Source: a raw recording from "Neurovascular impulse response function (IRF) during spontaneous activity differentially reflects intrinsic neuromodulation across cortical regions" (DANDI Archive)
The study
The authors use widefield imaging of dorsal cortex in awake, head-fixed mice to compare spontaneous neuronal activity, haemodynamics and release of norepinephrine or acetylcholine, with pupil, whisking and body movement tracking arousal.

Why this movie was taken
It is one of many resting-state recordings collected to relate these signals; it was not chosen for its content and may be uneventful. Female Thy1-jRGECO1a mouse, windows over both hemispheres, anterior up (picture may be rotated or mirrored). Left: population neuronal calcium (jRGECO1a, -5.2 to +8.0% dF/F). Middle: acetylcholine (GRAB-ACh, -3.0 to +6.5%). Right: total haemoglobin (blood volume, -2.2 to +2.5 uM). All show the same field as change from each pixel's clip median, brighter is more; single cells are not resolved. 54 s excerpt, 181 frames, 0.3 s apart; the middle and right panels have every second frame interpolated. Fluorescence is haemoglobin-corrected but vessel artefacts can remain; motion and bleaching are uncorrected. No stimulus. Pupil (2 s means) is smallest at 10-12 s and largest at 20-22 s, when body movement is also highest. No spatial scale.

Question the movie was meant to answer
How do spontaneous calcium, acetylcholine and blood volume vary over the cortex, and does their relation change with arousal?

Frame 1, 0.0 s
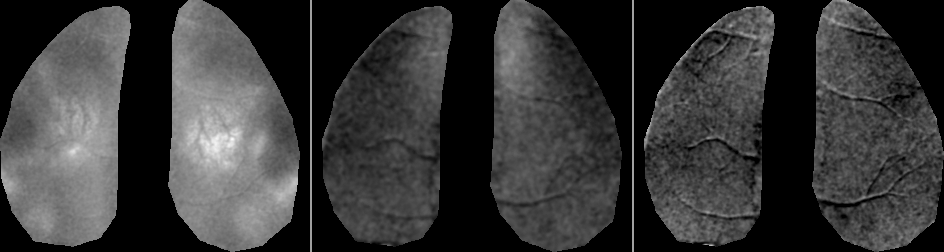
Excitatory neurons across the dorsal cortex of both hemispheres are being read together with one of their modulators and their blood supply. In this Thy1 line, jRGECO1a sits mainly in pyramidal cells (PMC6181368), so its signal pools calcium from many cell bodies, dendrites and axons. GRAB-ACh reports extracellular acetylcholine, which comes largely from basal forebrain axons and in other work rises with arousal and movement. Total haemoglobin reports local blood volume, which usually follows neuronal activity by about a second or more as arterioles dilate. The recording asks how these three covary without a stimulus, and whether arousal changes their coupling.

At the start, calcium is unevenly distributed: matching central patches, probably limb somatosensory cortex, are active in both hemispheres and more strongly in one, posterior and posterolateral cortex is modestly active, and a far-lateral strip between is below its median. This rough mirror symmetry fits homotopic areas coupled through the callosum or by shared thalamic input. Acetylcholine is low except for slightly higher anteromedial, probably frontal, cortex. Blood volume is below its median almost everywhere, with no counterpart to the calcium patches; they may be too recent for the vessels to have responded, but one frame cannot show that. The paired bright and dark edges along vessels fit a small shift of the brain.

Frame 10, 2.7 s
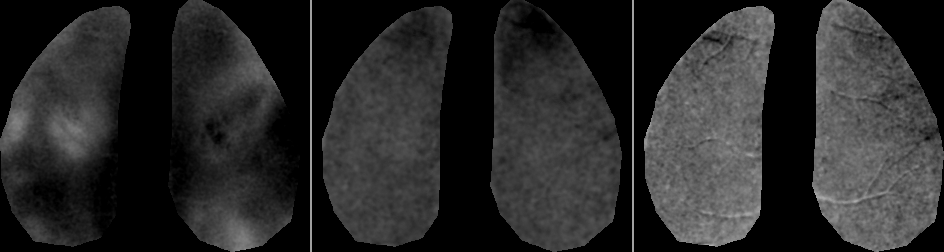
Pyramidal populations in the paired somatosensory patches fire a second, stronger burst and then quieten together. Both nearly shut off at 0.3 s, jump to about 5% above their median at 0.6-0.9 s, with the weaker patch now matching its partner, and have largely collapsed by 1.2 s. Such fast bilateral switching suggests drive shared through callosal or thalamic circuits. Brief lateral activity follows, but by 2.7 s calcium is below its median over nearly all the cortex, deepest along the midline and far laterally in one hemisphere; one former patch stays nearer its median than its counterpart, so the hemispheres are not locked together. Body movement averages only 4.5 mV over 2-4 s, below the recording's median, so this quiet may reflect stillness with little sensory input, though calcium alone cannot show a down state.

Acetylcholine rises broadly with the 0.6 s burst, most in frontal cortex, then falls, with frontal cortex lowest by 2.4-2.7 s. Blood volume climbs from its low start to about its median by 1.2-1.8 s, consistent with a lagging vascular response. Its spread is diffuse rather than patch-shaped, so global vasomotor drive or earlier activity may contribute.

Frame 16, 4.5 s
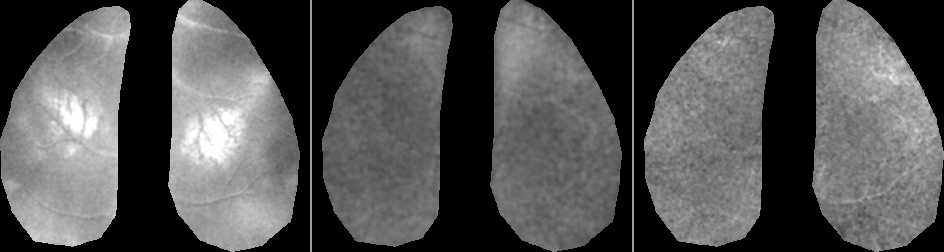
Pyramidal populations in the paired, probably limb somatosensory, patches fire together in a strong burst at 4.5 s. Both go from at or below their median to the top of the calcium scale within one 0.3 s step, as most of the cortex rises too. Such fast, mirrored recruitment suggests shared thalamic drive or callosal coupling, possibly with a small limb movement. Before this, the quiet phase lifts by 3.0 s; activity then shifts through one hemisphere's lateral cortex and is bilateral there at 4.2 s, while the central patches stay low. Lateral and limb areas are thus engaged separately.

Acetylcholine stays low, especially frontally, through 4.2 s, then rises anteromedially as the burst appears. This fits recruitment of basal forebrain axons, but interpolation prevents ordering the two. Blood volume in the more active anterolateral cortex climbs from low at 3.0 s to raised by 4.2-4.5 s, plausibly lagging the lateral activity. The burst has no vascular counterpart yet.

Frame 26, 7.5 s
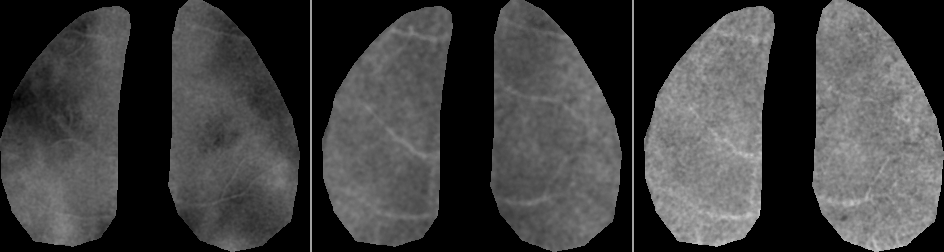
Pyramidal populations in the paired limb patches burst, shut off and burst again, suggesting repeated shared drive rather than one sustained activation. The 4.5 s burst lasts through 4.8 s and is largely over by 5.1 s; both patches peak again at 6.0 s, are weak at 6.6 s and fall below their median by 7.5 s. After both bursts, lateral cortex is briefly more active, mainly in one hemisphere (5.1-5.4 and 6.6-7.2 s, opposite sides), consistent with spread from limb areas or a separate input.

Acetylcholine accompanies both bursts but is broader and centred frontally. It is highest at 4.8 s, with the first burst, peaks again somewhat lower at 6.0 s and is nearly back to its median by 7.2 s, fitting phasic basal forebrain release with brief movement: the accelerometer averages 15.3 mV over 4-6 s, about three times the recording's median.

Blood volume is diffusely raised at 5.1-5.4 s and again by 6.9-7.5 s. At 6.0 s the large vessels, most strongly those draining to the midline, drop abruptly across their whole width and recover by 6.6 s. That favours brief venous emptying or compression during movement over a simple shift of the brain.

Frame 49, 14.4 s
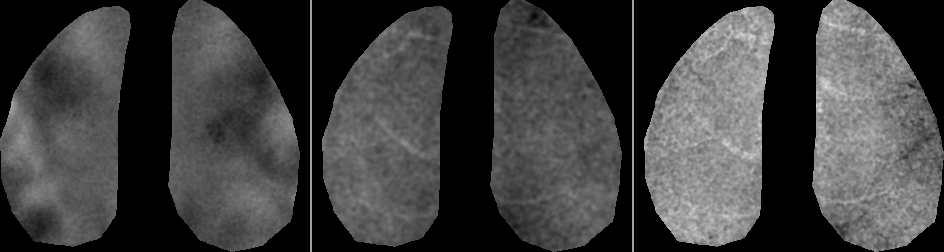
Pyramidal populations keep engaging somatosensory areas in changing combinations while the pupil reaches its minimum, so these bursts do not require a dilated pupil. Both limb patches fire a strong volley at 8.1 s (about 6%), leaving posterior cortex mildly active on both sides at 8.7 s. By 9.9 s lateral areas are active bilaterally; both limb patches fire at 10.8 s, only one at 12.0 s. At 12.3 s far-lateral cortex is strongly active in one hemisphere and deeply quiet in the other, at 12.6 s mirrored anterolateral foci flare while most cortex is quiet, and at 12.9 s both limb patches fire again, unequally. Such one-sided activity argues against obligatory callosal locking and suggests partly hemisphere-specific input. By 14.4 s both patches are low again.

Frontal acetylcholine rises after the 8.1 s volley and with the 10.8 s one, more in one hemisphere, but is low at 9.6 and lowest at 12.6 s. Movement near 10 mV, about twice the recording's median, continues at the pupil minimum, so movement remains a plausible driver of this phasic release.

Blood volume is low at 9.9 s, rises within about 0.6 s of the 10.8 s volley, dips and is broadly raised by 14.4 s, except laterally in one hemisphere. Its breadth suggests global vasomotion alongside any delayed local response.

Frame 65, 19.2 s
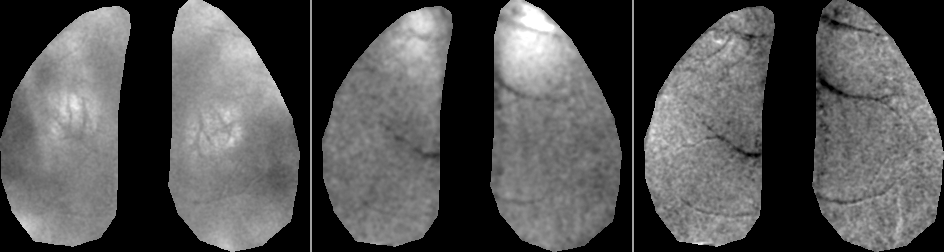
The cortex moves from scattered, low-acetylcholine activity into a more aroused state as a movement bout approaches: body movement is still modest over 18-20 s (8.3 mV) and, with the pupil, peaks at 20-22 s. Until 18.9 s pyramidal activity shifts among posterior, anterolateral and lateral areas, sometimes mirrored, as at 15.9 s, and sometimes mostly one-sided. By 19.2 s both limb patches fire within a broad rise that largely spares far-lateral cortex, consistent with limb sensory feedback plus shared drive.

Frontal acetylcholine is lowest around 15.0-16.8 s and already above its median at 18.6 s, when both limb patches are still quiet. It surges by 19.2 s, more in one hemisphere, to about the level reached with the 4.8 s burst. The early rise suggests basal forebrain recruitment that starts before the limb volley; uneven sensor expression could contribute to the asymmetry.

Blood volume falls from its raised 14.4 s level and has not yet risen with the burst, as expected of a lagging response. Large frontal and midline-draining vessels darken at 19.2 s as they did at 6.0 s, again as if briefly emptied or compressed, which would fit the start of movement.

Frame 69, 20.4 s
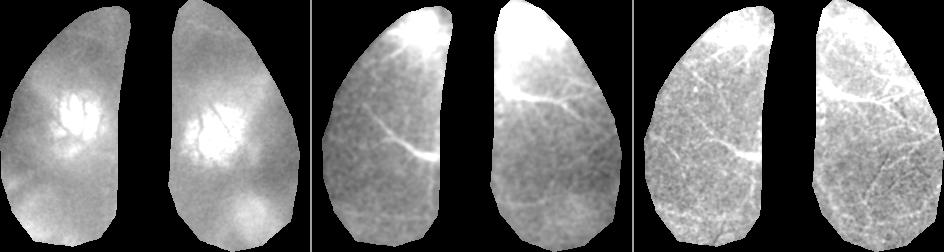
Pyramidal populations in the limb patches are driven in repeated volleys as the movement bout develops, probably by sensory feedback and motor-related input. Both patches strengthen at 19.8 s, collapse at 20.1 s and fire more strongly by 20.4 s. Posterior cortex, probably visual, becomes active bilaterally at 19.8 s and outlasts the collapse, so it is not simply following the limb drive.

Frontal acetylcholine builds and spreads backward, although frontal calcium stays modest. This suggests basal forebrain release that does not simply mirror local pyramidal activity; whether it dipped with the limb patches at 20.1 s is unknown, because that frame is interpolated.

Blood volume swings from about its median to high by 20.4 s, most strongly in frontal cortex rather than the limb patches, while posterior cortex and fine branches entering from the lateral edge begin to fill. Arousal-linked dilation, perhaps aided by acetylcholine, is plausible for the spreading branch signal. The emptying and refilling of large vessels fits transient compression, though motion remains possible. Matching bright vessels in the acetylcholine signal suggest haemoglobin artefact, but its frontal rise began while blood volume was near its median.

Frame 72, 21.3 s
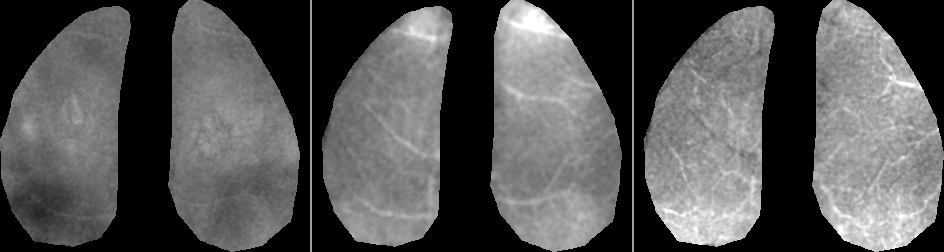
Pyramidal populations in both limb patches sustain this volley for about 0.6 s, then drop together to under a quarter of its height by 21.3 s. Before that, activity in one hemisphere spreads laterally (20.7 s), then anterolaterally (21.0 s), while its partner stays compact, suggesting uneven limb input or local recruitment. Posterior cortex fades, then falls below its median in one hemisphere and to about it in the other, so the ending is widespread, probably from lost shared drive or active inhibition. The fall is within the indicator's reach: in this Thy1 line jRGECO1a half-decays in 110-180 ms (PMC6181368), so firing could have stopped abruptly.

Frontal acetylcholine is still near its peak at 21.0 s although frontal blood volume has dropped to near its median, supporting real release; its lower 21.3 s value is interpolated, so it cannot be timed against the calcium fall.

Blood volume loses its frontal peak within 0.6 s, too quickly for arteriolar relaxation, so compression and refilling or motion is likely there. Posterior cortex instead keeps rising to almost 2 uM, about 1.2 s after its calcium peak, and branching vessels from the lateral edge brighten with it: a plausible local, delayed dilation.

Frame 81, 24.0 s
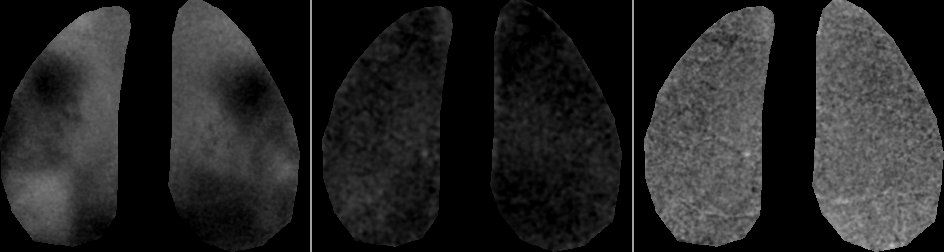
The cortex leaves the movement-associated state in steps: pyramidal populations in both limb patches fire one more strong volley at 21.9 s and a weaker one at 22.5 s, then fall silent as cholinergic tone collapses. Frontal acetylcholine loses most of its excess by 22.2 s, is nearly uniform by 22.8 s, then falls across both hemispheres to near the bottom of its range by 24.0 s. This suggests withdrawal of basal forebrain drive with continued clearance, as body movement drops to 6.6 mV over 22-24 s. Blood volume changes too little at the end to readily explain so broad a loss.

Posterior calcium rises in one hemisphere by 21.6-22.2 s, then bilaterally at 23.1 s as acetylcholine falls, so this activity does not need high acetylcholine. Mirrored anterolateral areas are active at 23.7 s and deeply quiet 0.3 s later, within a dip below median across almost all cortex at 24.0 s; only a posterolateral patch in one hemisphere stays near its median. Shared loss of drive or local inhibition could explain this.

Blood volume declines over about 2 s. At 21.6-22.8 s limb cortex holds slightly more than its surround, by up to 0.3 uM and mainly in one hemisphere, a weak but plausible delayed response to the volleys.

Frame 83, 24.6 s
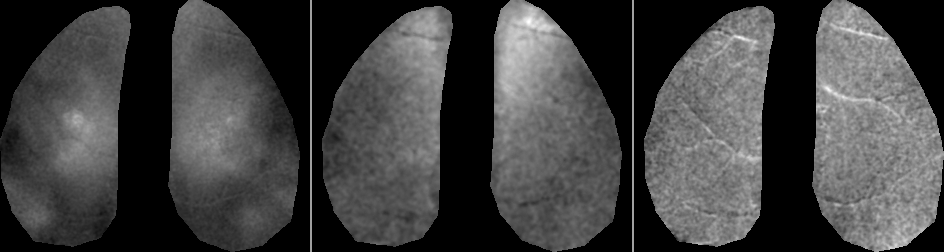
The cortex re-engages almost at once with renewed movement: the accelerometer averages 15.9 mV over 24-26 s, about three times the recording's median. At 24.3 s pyramidal activity recovers through medial cortex on both sides and one limb patch, posterior cortex climbs to just below its median, and lateral areas stay quiet. By 24.6 s this has contracted to modest activity around the paired limb patches and small posterolateral foci, and the anterolateral quiet zones have partly filled in. Widespread shared drive that leaves a limb response is plausible, but vessel lines in the calcium signal at 24.3 s suggest motion added to the broad rise.

Acetylcholine rebounds from its floor within 0.6 s, most in frontal cortex and more in one hemisphere, as in earlier surges. This fits a fresh phasic basal forebrain volley, notable because the limb patches reach little more than 1%: cholinergic release and movement can rise without a strong limb volley. Interpolation prevents timing it against calcium. Tissue blood volume rises by only about 0.6 uM, so haemoglobin does not readily explain the rebound. Vessel contrasts return with the movement.

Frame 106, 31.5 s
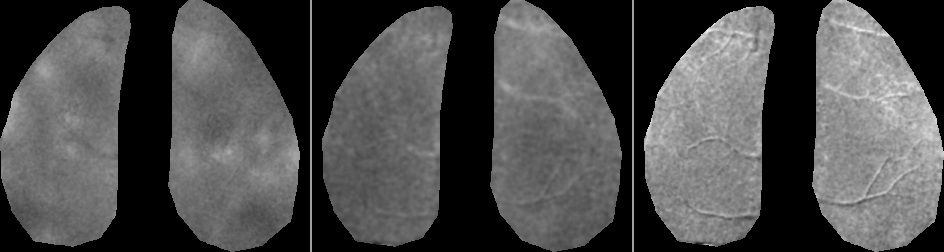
The cortex settles into a state of mostly low acetylcholine in which pyramidal activity alternates between lateral and posterior areas, while the limb patches show only a weak paired burst at 28.8 s. At 27.0 s lateral cortex, probably including whisker somatosensory areas, is deeply quiet on both sides while posterior cortex is active; by 28.2 s this has reversed. Both regions are partly active at 29.1-30.3 s, posterior cortex is deeply quiet again at 30.6 s with lateral cortex active, and activity is weaker and patchier by 31.5 s. This mirrored alternation suggests separate bilateral thalamic or callosal networks, perhaps with competition between them, but the regions are not strictly opposed.

Frontal acetylcholine loses its 24.6 s surge by 25.8 s and then fluctuates: small pulses at 27.6 and 28.8 s, the second with the weak limb burst, a sharp low at 29.4 s, and recovery to about its median by 31.2-31.5 s. Basal forebrain drive is probably intermittent rather than simply withdrawn.

Blood volume dips broadly at 27.0 s and rises by 28.2 s without copying the alternating areas, favouring global vasomotion. Its later rise at 28.8 s is strongest frontally and in large vessels. Vessel lines that reverse sign in the acetylcholine signal probably reflect motion or residual haemoglobin.

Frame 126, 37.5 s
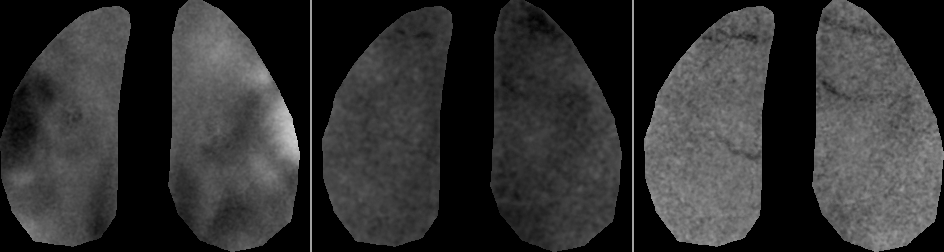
Pyramidal populations in the paired limb areas fire two more strong volleys, at 34.5 and 36.3 s, then mirrored lateral areas split apart. Posterior, probably visual, cortex is quiet on both sides at 32.4 s, and activity is low almost everywhere by 33.6 s, a spell when body movement averages only 5.9 mV. At 34.2 s frontal cortex and one far-lateral area become active; at 34.5 s both limb patches burst with small paired posterolateral foci, and movement is high over 34-36 s. The second volley, matched in both hemispheres, comes with raised frontal calcium. By 37.5 s lateral cortex is strongly active in one hemisphere and deeply quiet in the other, as at 12.3 s, consistent with one-sided whisker input, perhaps with interhemispheric inhibition.

Frontal acetylcholine peaks at 31.8 s with modest frontal and limb calcium, is low at 33.6-34.2 s, and is raised 0.3 s after each volley (34.8 and 36.6 s) before falling by 37.5 s. This repeats the pairing of limb bursts with phasic basal forebrain release, while the 31.8 s pulse shows that release does not need a strong volley.

Blood volume dips at 35.4 s, with vessel contrasts suggesting motion, then returns near its median. Limb cortex holds barely more than its surround, about 0.15 uM, at 35.4-36.0 s, too little to be sure of a delayed response.

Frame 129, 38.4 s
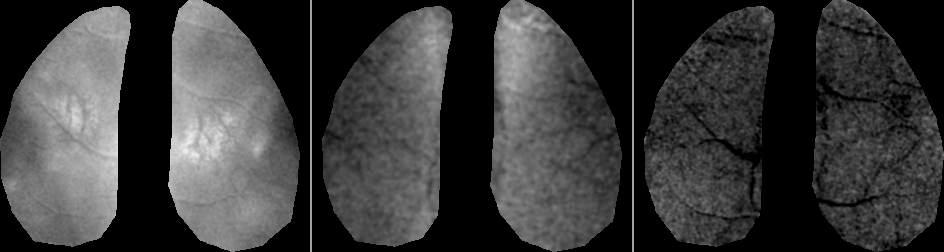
Pyramidal populations in both limb patches are recruited abruptly, probably with a new movement and brief arousal. The one-sided lateral activity collapses by 37.8 s, when calcium is low over nearly all cortex and only small anterolateral and posterolateral foci stand out. The asymmetry was therefore very brief, which weakens my suggestion of interhemispheric inhibition. At 38.1 s calcium plunges further across anterior and lateral cortex on both sides, including the limb patches, while medial and posterior cortex recovers above its median; by 38.4 s it rises almost everywhere, most in the limb patches. A shared pause in firing followed by sensory or callosal drive is possible, and this line's jRGECO1a decays fast enough (half-decay 110-180 ms, PMC6181368) to follow it, though motion may deepen the drop.

Acetylcholine goes from low to frontally raised between 37.8 and 38.4 s, fitting phasic basal forebrain release, although interpolation hides its order relative to calcium. Blood volume falls broadly and along large vessels, as at 6.0 and 19.2 s, probably through compression or emptying with movement. Vessels in the acetylcholine signal darken along with haemoglobin, so residual artefact would pull that signal down and cannot readily explain its frontal rise.

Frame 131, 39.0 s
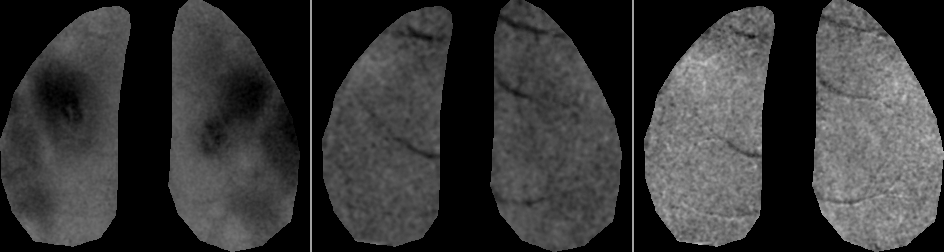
Pyramidal populations in both limb patches lose their burst within 0.3 s, and by 39.0 s they and the adjoining anterolateral cortex have dropped into a deep, mirrored quiet, while medial and posterior cortex stays nearer its median. A local rebound from the volley, through recruited interneurons or loss of thalamic drive, would explain why the quiet centres on and beside the areas that just fired. It resembles the anterolateral silence at 24.0 s, but calcium alone cannot show inhibition.

Frontal acetylcholine falls from raised to low in the same 0.6 s, faster than after the 20-22 s bout, suggesting a brief pulse of release rather than sustained tone. Blood volume swings the opposite way, from low back to about its median across the cortex. That is too fast and diffuse for dilation triggered by the burst; refilling after compression or motion is likelier. Because acetylcholine's vessels have tended to move with haemoglobin, this refilling would raise rather than lower the sensor signal, which makes the 38.4 s pulse and its loss more likely to be real.

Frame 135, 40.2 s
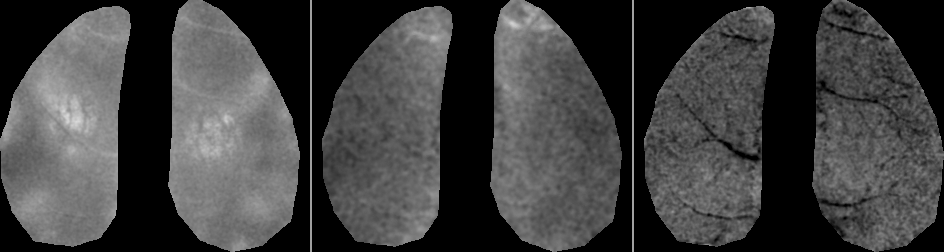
Pyramidal populations leave the post-burst quiet within about 0.6 s and build to another paired limb volley, so the mirrored silence was a brief pause within a continuing episode, probably of movement. At 39.3 s the limb areas recover first while adjoining anterolateral cortex stays low, and a lateral focus appears in one hemisphere. Weak activity in both limb patches and posterior cortex at 39.6 s gives way to bilateral far-lateral activity at 39.9 s, as posteromedial, probably retrosplenial, cortex dips on both sides. By 40.2 s both limb patches fire, with arms reaching anterolaterally, suggesting successive shared sensory or thalamic inputs.

Frontal and medial acetylcholine rises by 39.6 s, before the strong volley and while blood volume is still raised. Falling haemoglobin therefore cannot readily explain it, making real basal forebrain release likelier than in the preceding pulse. Blood volume then drops broadly and along large vessels by 40.2 s, probably from renewed motion or compression, and the matching bright frontal vessels in the acetylcholine signal are likely artefact.

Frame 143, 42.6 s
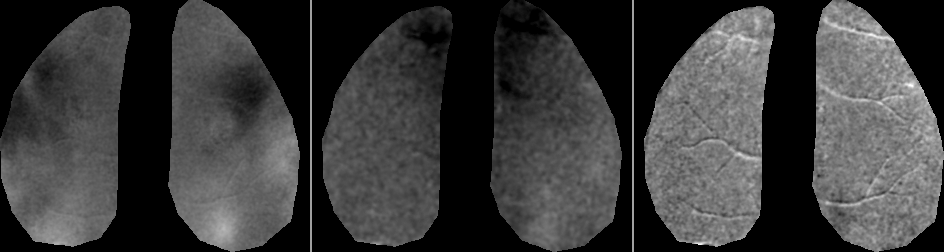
Pyramidal populations end the limb volley by passing activity to far-lateral cortex, probably face or whisker somatosensory areas. By 40.5 s both limb patches are silent while lateral cortex is active on both sides. A weaker paired limb burst at 41.7 s is again followed by bilateral lateral activity at 42.0-42.3 s, with a strong posterior focus in one hemisphere. This repeat suggests coordinated limb and face input or corticocortical spread. Between volleys the hemispheres diverge, with far-lateral quiet much deeper in one at 41.1 s. By 42.6 s mirrored anterolateral cortex is quiet, as at 24.0 s, but posterior cortex is now slightly above its median on both sides. Movement, 12.4 mV over 40-42 s, falls to 5.3 mV over 42-44 s, so this may be a state of returning stillness.

Acetylcholine falls by 41.1 s, stays low through the second volley and becomes lowest frontally by 42.6 s, so weak limb recruitment does not require a matching cholinergic surge. Basal forebrain drive is probably withdrawn, although dark vessel-like bands suggest artefact deepens the frontal loss.

Blood volume recovers from its 40.2 s drop to about its median by 42.6 s; only large vessels and frontal cortex rise clearly above it. Refilling or a shift of the brain explains much of this, and no limb-shaped response is visible.

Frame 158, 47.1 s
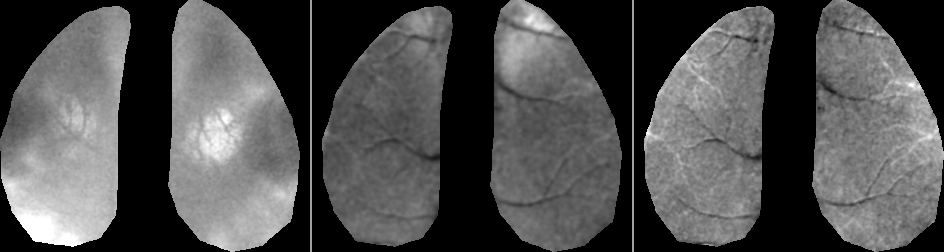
Pyramidal populations swing between posterior and lateral networks, then join in a strong limb and posterior burst. Posterior, probably visual, cortex flares on both sides at 43.5 s with one far-lateral area, falls deeply quiet on both sides at 43.8-44.4 s, recovers by 45.0 s and quietens again at 46.2 s; lateral cortex, mainly in one hemisphere, is active during the lows. This repeats the 27-28 s alternation, supporting separate bilateral thalamic or callosal networks. Both limb patches fire from 46.5 s, and by 47.1 s one is much stronger, with intense posterior activity in the opposite hemisphere and quiet lateral cortex. The mouse is nearly still over 42-46 s and moves again over 46-48 s.

Frontal acetylcholine recovers by 45.0 s, mainly in one hemisphere, and climbs to a peak around 46.8 s with the burst. Its rise begins about 1.5 s before the limb patches fire, too early for interpolation alone to explain, suggesting basal forebrain drive builds first.

Blood volume peaks at 43.2-44.1 s in frontal cortex and large vessels, hardly at all posteriorly, then declines over seconds. Its slow course during stillness makes some real filling or dilation likely. Paired vessel edges at 47.1 s suggest renewed motion.

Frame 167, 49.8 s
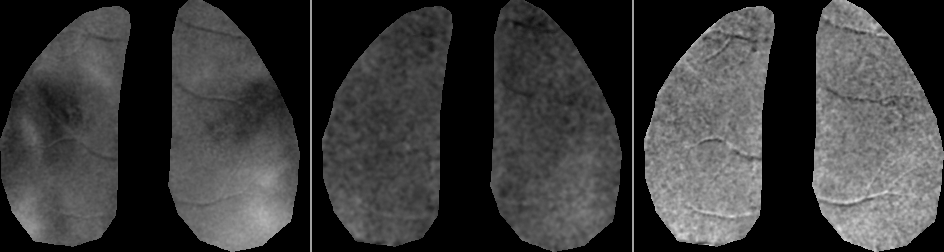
Pyramidal populations fire one more limb volley, mostly in one hemisphere, before mirrored anterolateral and limb areas fall quiet with posterior cortex active, mainly on one side. The 47.1 s burst persists at 47.4 s, is gone by 48.0 s, returns at 48.6 s far more strongly in one limb patch than its partner, and collapses by 48.9 s. Modest lateral or posterolateral activity follows both, again suggesting coordinated face input or corticocortical spread. Posterior cortex in one hemisphere swings from intense activity to deep quiet by 49.2 s, then recovers, possibly through local inhibition or lost thalamic drive.

Frontal acetylcholine eases at 48.0 s, surges in both hemispheres with the second volley although that volley is one-sided, is only slightly raised by 49.2 s, and is low by 49.8 s. This fits a brief basal forebrain pulse shared across hemispheres. Falling blood volume at 48.6 s does not readily explain the surge, because acetylcholine's vessels have mostly moved with haemoglobin.

Blood volume swings quickly, with paired vessel edges at 47.4-47.7 s showing motion, and ends slightly raised, mostly posteriorly, where strong calcium at 47.1-47.4 s preceded it; some delayed dilation is possible there.

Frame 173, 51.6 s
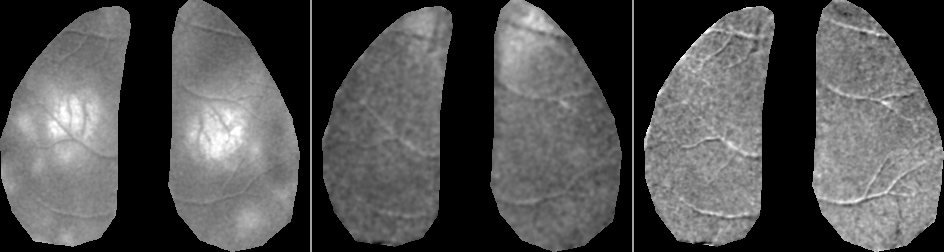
Pyramidal populations break the mirrored quiet within 0.3 s and fire two paired limb volleys, so that quiet again leaves limb cortex readily excitable. The first volley, at 50.1 s, has arms reaching anterolaterally and is mostly over by 50.4 s. After weak activity at 50.7 s and modest lateral activity at 51.0 s, the second builds over about 0.6 s, stronger in one hemisphere at 51.3 s and matched in both by 51.6 s. It recruits broader patches plus smaller lateral and posterior foci, suggesting different limb inputs. Body movement averages 16.0 mV over 50-52 s, about three times the recording's median, and whisking is more than twice its median, which supports sensory feedback as a driver.

Frontal acetylcholine follows the same rhythm: slightly raised at 50.4 s, lower at 51.0 s, highest at 51.6 s and greater in one hemisphere, consistent with a weak and then a stronger basal forebrain pulse.

Blood volume drops by 50.4 s and recovers by 51.6 s without a limb shape, probably through motion or compression. Acetylcholine's vessel lines follow it in sign, suggesting overcorrection there; the resulting error is small beside the 51.6 s frontal rise, which favours real release.

